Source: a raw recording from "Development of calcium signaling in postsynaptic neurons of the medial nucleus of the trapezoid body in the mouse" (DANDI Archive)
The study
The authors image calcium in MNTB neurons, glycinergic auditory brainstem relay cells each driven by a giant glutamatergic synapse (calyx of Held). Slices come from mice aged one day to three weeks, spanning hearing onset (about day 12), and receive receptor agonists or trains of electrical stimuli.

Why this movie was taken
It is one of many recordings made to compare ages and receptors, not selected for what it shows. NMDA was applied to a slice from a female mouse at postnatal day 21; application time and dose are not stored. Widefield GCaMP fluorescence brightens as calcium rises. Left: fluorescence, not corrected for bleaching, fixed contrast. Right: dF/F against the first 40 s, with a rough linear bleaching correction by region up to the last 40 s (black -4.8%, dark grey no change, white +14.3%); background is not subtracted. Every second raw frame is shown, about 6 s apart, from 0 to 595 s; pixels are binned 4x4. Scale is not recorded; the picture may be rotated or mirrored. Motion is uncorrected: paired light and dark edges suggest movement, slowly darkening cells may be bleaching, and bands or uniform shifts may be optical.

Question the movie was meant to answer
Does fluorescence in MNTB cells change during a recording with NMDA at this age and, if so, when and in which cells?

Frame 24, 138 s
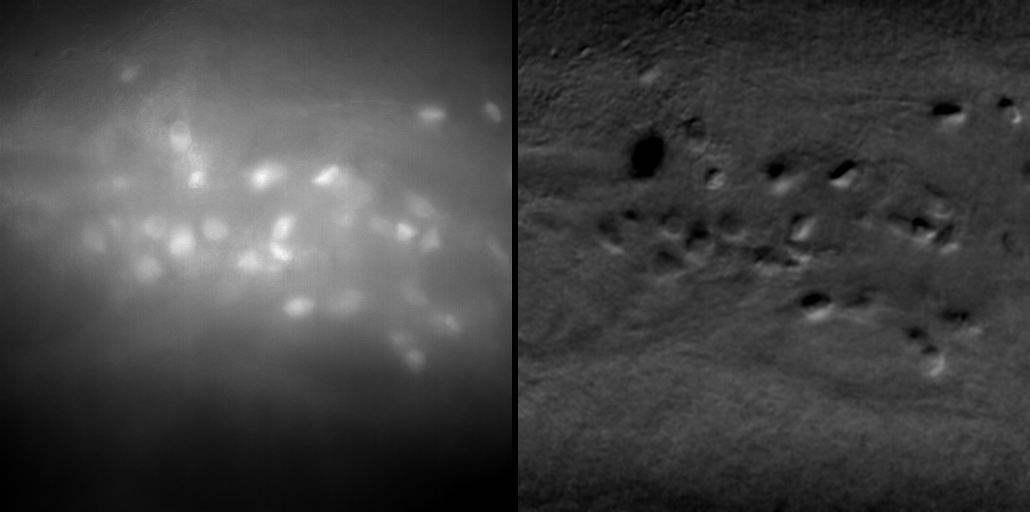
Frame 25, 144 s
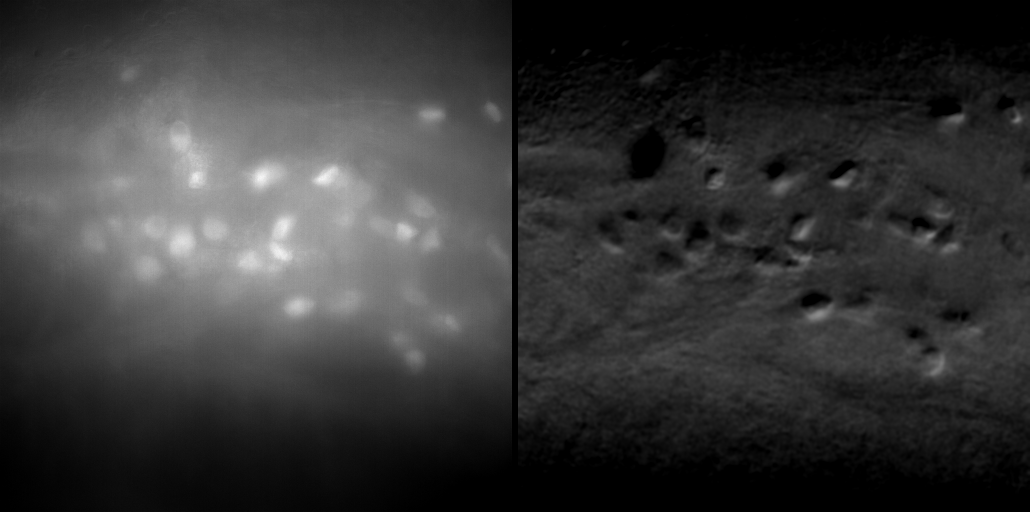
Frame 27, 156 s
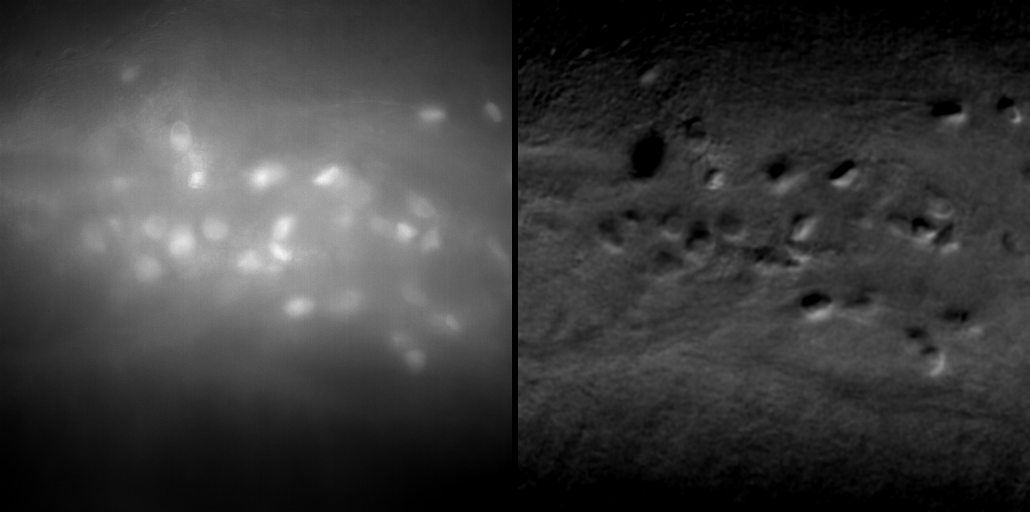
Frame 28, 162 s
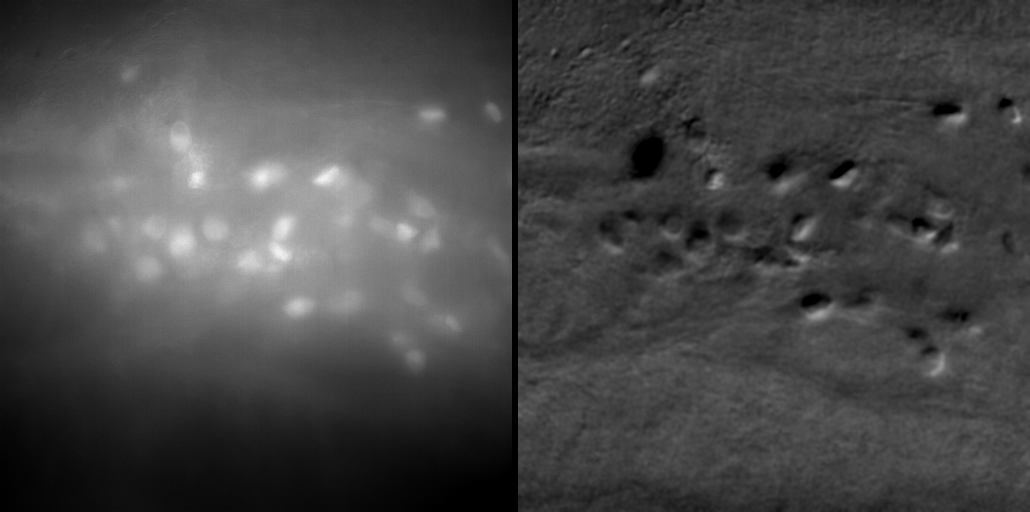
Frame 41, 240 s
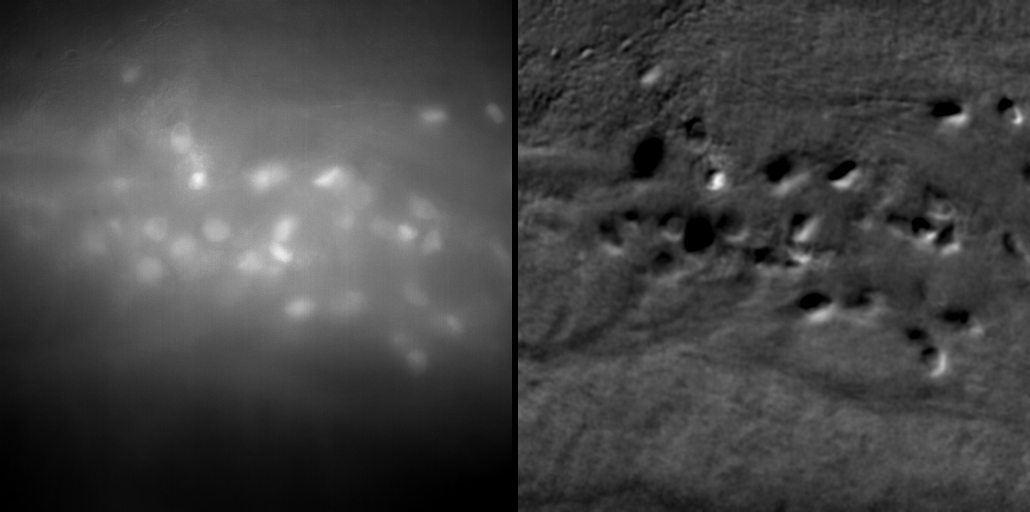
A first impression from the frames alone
A single small soma brightens by about 29% above its surroundings and stays high. Seen: raw fluorescence of this cell rises from about 150 s to 192 s while surrounding tissue fades, and it stays raised for the rest of the movie; no other soma shows the same step. Earlier measurement in the notes found that light summed over a wider area also grows, which weakens refocusing as the sole cause. Inference: sustained calcium entry with poor clearance, possibly retained NMDA receptor current, a different cell type such as a glial or non-principal cell (it is unusually small), or early injury. The lack of decay over minutes is unusual for a healthy calcium transient.

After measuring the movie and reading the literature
One cell in 33 brightened in this recording
In one brainstem slice from a three-week-old mouse, one small fluorescent cell of 33 measured brightened at about the time NMDA probably arrived and stayed brighter than its surroundings to the end, but whether the drug, injury or something else caused it is untested.

The cause of this event cannot be tested here: no vehicle or antagonist recording was available, and the drug time is not stored. What can be tested is whether one cell really brightened.

It did. By three weeks, mouse MNTB neurons have largely lost their NMDA calcium response; the source paper gives a slice mean of 2.7%. In this P21 slice 1 of 33 detected somata gains 25-30% in light above its surroundings between about 150 and 192 s. It is first of 33, robust z 7.4, beyond all 284 random apertures, and sham windows yield no responder in this movie. The gain is soma-shaped and one-signed, and light summed over 16-20 px grows by about 20%, where artificial blur changes that sum by under 3%.

Several measurements cut the other way. Raw brightness does not stay raised: no frame after 46 exceeds the earlier mean; only the excess over fading surroundings persists. Whole-ROI rise, the authors' method, is 0.4-2.1%, or 6-8% over the extrapolated fade, of which about 2% is shared by the median soma. The soma narrows by about 2 px, its contrast creeps up later, and at r=16 one other soma scores higher (1.33 against 1.22). Refocusing may therefore contribute.

Timing favours the drug. This cell reaches a 25% criterion at frame 29; responders in four of five other movies have median onsets at frames 26-32. But the P21 NMDA movies disagree: 19 of 55 somata in one, 0 of 20 in a blurrier one. With responders elsewhere at this age, a responding cell is not in itself surprising. Plateaus are not unique either: 18 of 101 responders in the other movies end at 80% or more of their peak, though none that stays there throughout is small.

Why this cell does not recover is untested. Two somata in the slice lose fluorescence abruptly, at about 42 and 180 s, the first probably before the drug arrived; no comparable loss below baseline appeared in the other five movies. Slice damage is thus a serious rival, and single-neuron loss of calcium control under excitotoxic glutamate is known. Glia are disfavoured by the GlyT2-Cre driver; the cell is third smallest of 33, which does not identify it.

Averaging 8-12 cells per slice would dilute such an event, and no passage I read describes it. What is left as new is one described cell. It is a modest event, most likely a residual NMDA response or a failing cell; vehicle and AP5 recordings at P21 would separate these.

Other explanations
1) Calcium deregulation or injury not specifically caused by NMDA, about 25%. For: no recovery, narrowing, small profile (16.0 px against a median of 22.7, third smallest of 33), and 2 of 33 somata in this slice dim abruptly, (155,129) at about 42 s and (238,182) at about 180 s; no such loss below baseline was found in the other five movies. The two steep falls flagged in the AMPA movie are decays of transients from above baseline. Against: the rise starts about 4 frames before the nearby loss, 63 px away; timing fits drug arrival. That dimming means membrane rupture is untested. Drug-evoked injury overlaps with the best explanation.
2) Refocus, drift or change of cell shape, about 15%. For: width falls about 2 px, the field drifts and slowly defocuses, late creep, one other soma scores higher at r=16. Against: blur control, flat edge gradient, one-signed difference. In-plane blur is an imperfect model of axial movement through overlapping tissue.
3) Differential bleaching, under 5% for the step, though it can inflate ratio persistence.
Cell type is a separate, untested question: GlyT2-Cre expression disfavours glia; a non-principal glycinergic cell is possible.

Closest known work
Nearest: PMC13679670 (opened), same dataset; small non-zero mean NMDA response at P21. Left as new: only the description of one individual cell, 1 of 33, with a plateau.
PMC9313431 (opened, keyword passages): cultured rat cortical neurons under 100 uM glutamate lose calcium control one by one at stochastic times (50 of 174 vehicle cells in one table). Same: single cells fail among others that do not. Differs: culture, 40 min glutamate, different indicator, and a delay after a first rise; none is clear here.
PMC13197447 (opened; keyword search for NMDA returned no match): not informative.
PMC8863736, PMC4114201: seen only as abstracts in search results.

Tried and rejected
Illumination bands or whole-field change: local-ring normalisation, no other soma steps. Dimming neighbour lowering background: raw aperture light rises by 229 units at r=4 from frame 25 to 33, ring sectors fall similarly. Noise: 284 random apertures and sham windows. Saturation and decode choice. Projection or averaging: single-plane widefield, no projection; 4x4 binning and every second frame cannot create an 8-frame rise in one soma, but widefield overlap, 8-bit display decoding and skipped frames limit amplitude and onset, and axial motion is not excluded. Not run because no file allows it: vehicle, AP5, cell identity. Searches found no report of this event; they match titles and abstracts only.

